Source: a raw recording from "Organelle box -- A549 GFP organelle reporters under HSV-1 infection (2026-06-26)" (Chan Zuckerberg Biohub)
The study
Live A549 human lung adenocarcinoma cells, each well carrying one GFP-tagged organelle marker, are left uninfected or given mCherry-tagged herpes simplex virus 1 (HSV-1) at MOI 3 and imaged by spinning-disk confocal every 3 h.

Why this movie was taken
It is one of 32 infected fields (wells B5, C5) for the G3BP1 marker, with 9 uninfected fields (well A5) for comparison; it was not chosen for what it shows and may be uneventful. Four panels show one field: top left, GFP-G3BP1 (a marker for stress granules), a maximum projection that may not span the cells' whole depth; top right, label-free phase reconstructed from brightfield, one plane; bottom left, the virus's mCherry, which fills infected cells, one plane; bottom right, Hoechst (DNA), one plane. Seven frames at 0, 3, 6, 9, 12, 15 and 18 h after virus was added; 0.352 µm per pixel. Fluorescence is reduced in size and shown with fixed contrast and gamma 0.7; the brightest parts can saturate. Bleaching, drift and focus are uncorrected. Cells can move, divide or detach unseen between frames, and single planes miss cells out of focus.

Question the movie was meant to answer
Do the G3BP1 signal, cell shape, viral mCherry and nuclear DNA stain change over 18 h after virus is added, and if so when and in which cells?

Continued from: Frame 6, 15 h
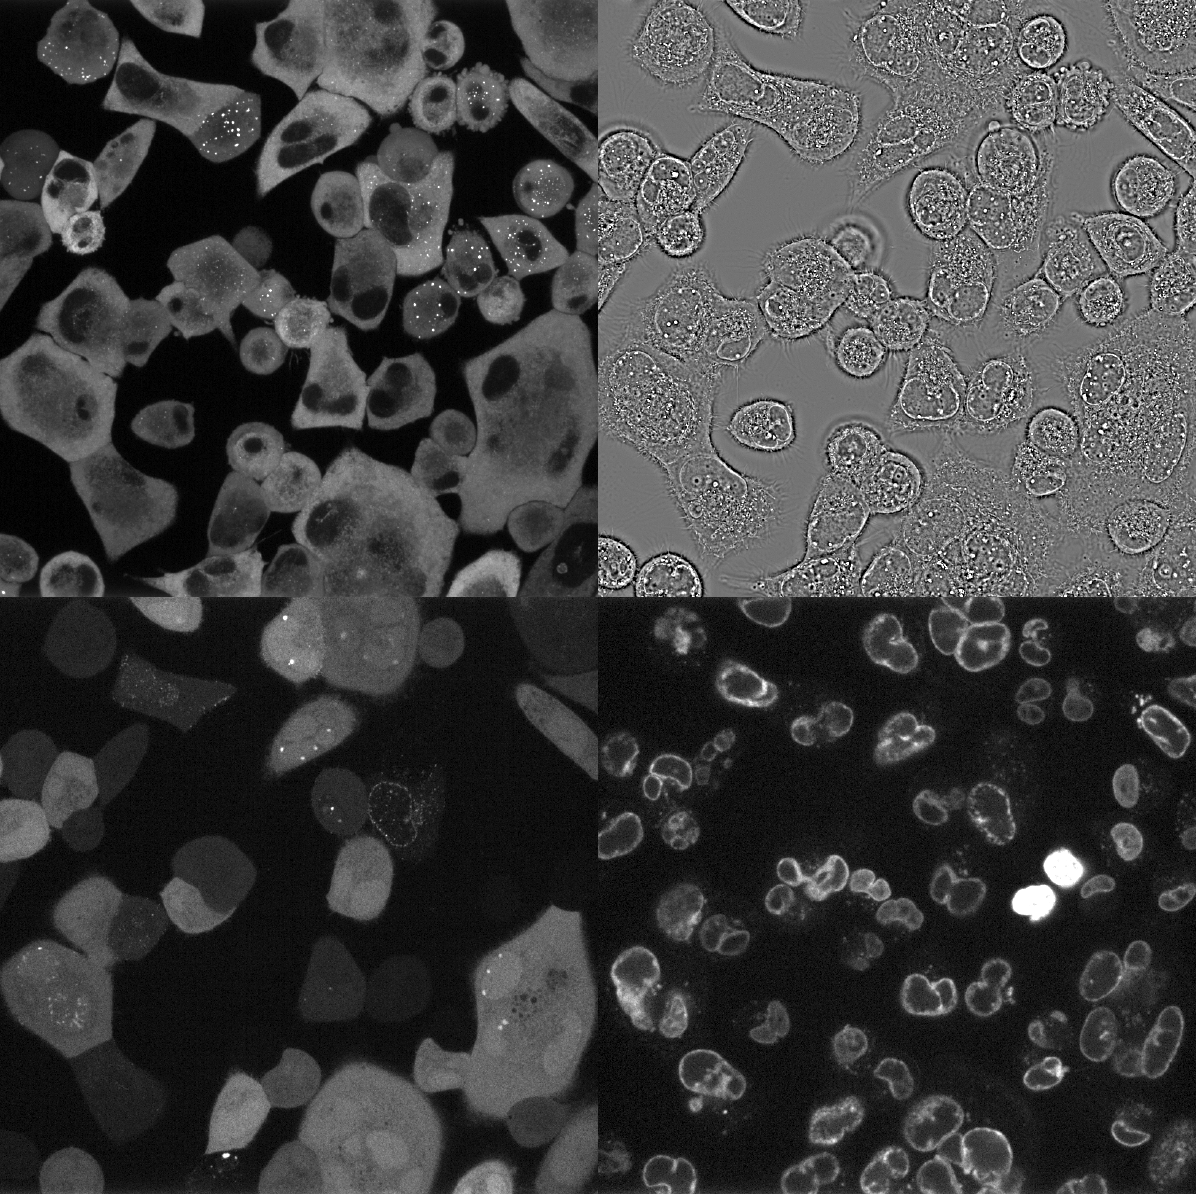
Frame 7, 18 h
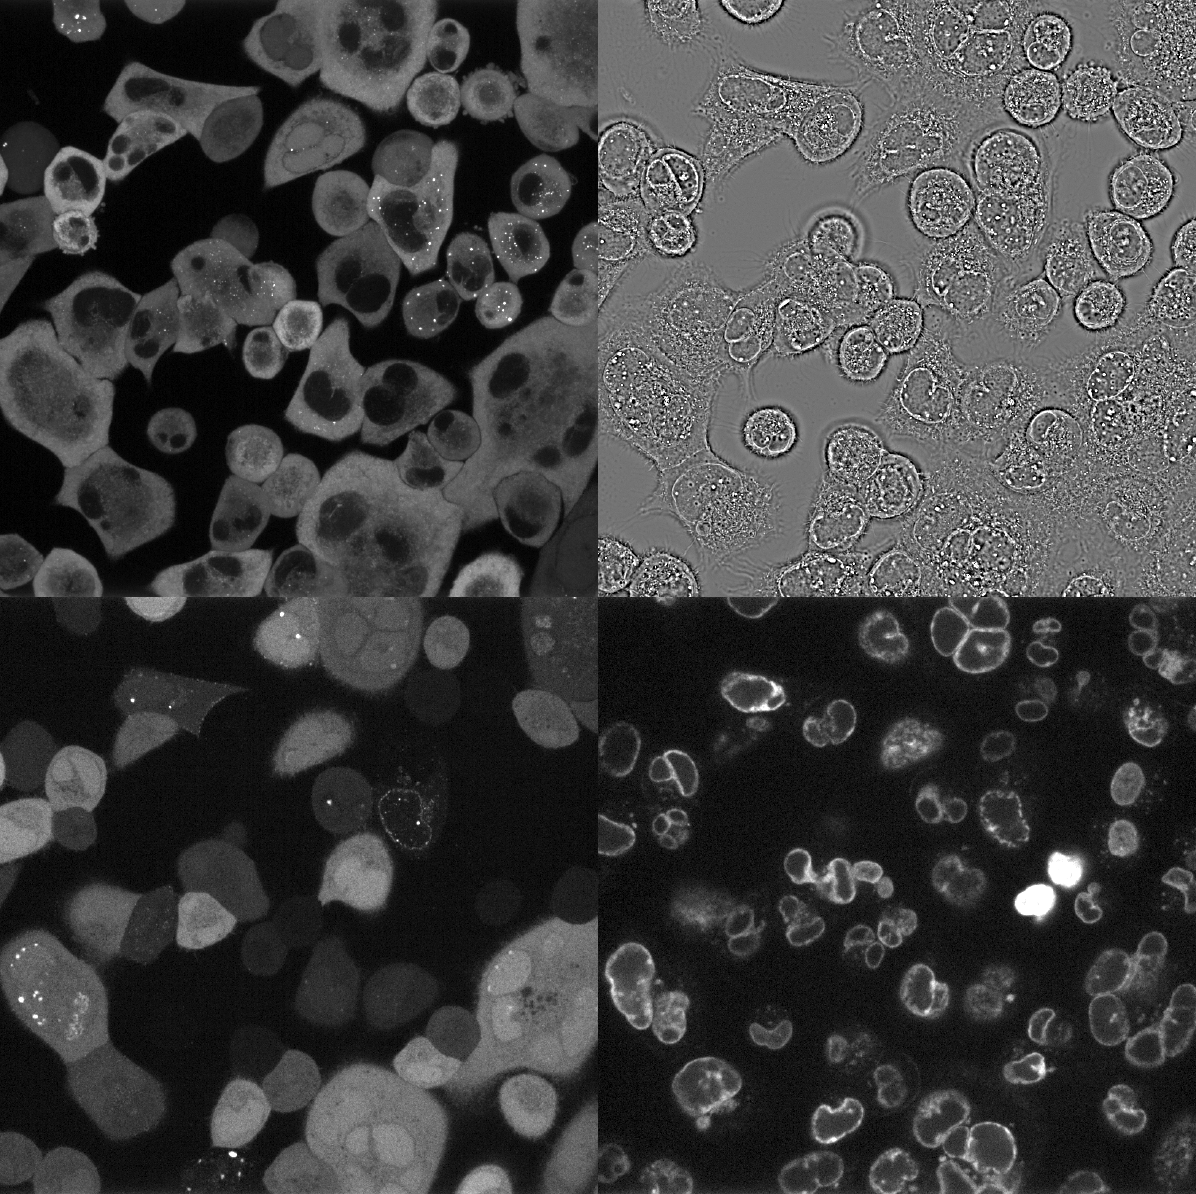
Viral expression keeps spreading, to roughly fifty mCherry-positive cells, without a matching stress-granule wave or widespread lysis. Most positives still hold G3BP1 diffuse. mCherry foci in one large cell have become larger and brighter, and mCherry remains richer in the nuclei than in the cytoplasm of another.

A striking change is loss of nuclear G3BP1 exclusion. In one spread, mCherry-positive cell whose nuclei held about an eighth of the cytoplasmic GFP at 15 h, they now match the cytoplasm, which has dimmed, while the Hoechst stain has turned mottled. An infected neighbour's nuclei have filled to about half the cytoplasmic level, and a large infected cell at the field edge has lost its nuclear shadow. Their nuclear barrier may have failed, or virus may be altering transport: in HSV-1-infected Vero cells G3BP1 is found in nuclei with ICP0 and ICP4 [PMC11998503]. Mitotic breakdown seems less likely in flat cells that keep nuclear outlines.

Granules remain dynamic. The negative cell beside the speckled one has lost its prominent granules, still without clear mCherry, while a small, formerly blebbing cell, now weakly mCherry-positive, has gained bright ones. They persist in the cell with perinuclear mCherry dots, both intensely Hoechst-stained cells and a dim positive cluster. Infection and granules thus often separate, but not exclusively. Overall cell cover barely changes, so the respreading has levelled off.

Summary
G3BP1 stays dispersed in the cytoplasm until translation stalls, then condenses with mRNA into stress granules. HSV-1 replicates in the nucleus, and its vhs and Us11 proteins are known to block the PKR signalling that triggers this response [PMC6513825]. At 0 h the A549 sheet was mostly spread, with smooth G3BP1 and no mCherry. Small granules appeared in two mCherry-negative cells by 3 h and in about ten by 6 h, as cells contracted and gaps opened. mCherry became detectable in two large cells (and a trace at the field edge) at 6 h, then in about sixteen cells at 9 h, thirty at 12 h, forty at 15 h and fifty at 18 h. Most positive cells kept G3BP1 diffuse, while many of their nuclei showed cleared interiors and Hoechst-stained rims, as expected when replication compartments displace chromatin. Granules came and went in individual cells without a field-wide wave. Cell cover fell to about 54% at 12 h, recovered to 64% at 15 h as cells respread, then levelled off. Widespread lysis was not seen.

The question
All four features changed, but the movie answers only partly. mCherry is clearest, rising from 6 to 18 h. Granules begin at 3 h, mostly in mCherry-negative cells, with exceptions among positives from 9 h. Contraction runs from 6 to 12 h in cells of both kinds and partly reverses by 15 h; two other infected fields contracted similarly but did not recover. Hoechst rims accompany mCherry from 6 h and also appear in mCherry-negative nuclei here. Three uninfected fields almost never show such rims, so many negative cells are probably infected below detection, although focus differs. Those uninfected fields also have no mCherry, gain cell cover and show only isolated G3BP1 specks, so these changes belong to the infected wells. They come from one sparser well, however, which limits the comparison. Diffuse GFP dims by about 30% here but hardly at all in two uninfected fields, so bleaching alone is unlikely to explain it. Active granule suppression by the virus remains unproven.

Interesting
1. In one spread positive cell, nuclei that excluded G3BP1 at 15 h match the cytoplasm at 18 h, and their chromatin turns mottled. A neighbour's nuclei fill about halfway and an edge cell loses its nuclear shadow. The barrier may have failed, as wild-type HSV-1 dilates nuclear pores in Vero cells [PMC6584977], or G3BP1 may be drawn in, as pseudorabies IE180 does [PMC11998503]. The redistribution is clear, its cause is not. Imaging every few minutes with a lamin label and an inert nuclear-excluded reporter would separate these.

2. One cell shows mCherry dots at 9 h that gather around its hollow nucleus by 12 h and form a ring at 15 and 18 h. Diffuse mCherry stays low while granules accumulate. The cleared nucleus suggests replication began, perhaps with later expression held back in a cell that failed to block the stress response. I am fairly sure of the pattern, unsure of its meaning. Staining for capsid, ICP8, phospho-eIF2α and a second granule protein would test it.

3. mCherry appears first in large cells, and by 18 h several large positives are multinucleate. Large cells may capture more virus, or virus may drive fusion. Multinucleate cells at 0 h make fusion uncertain. Mixing two differently labelled populations, with viral fusion blocked in controls, would decide.

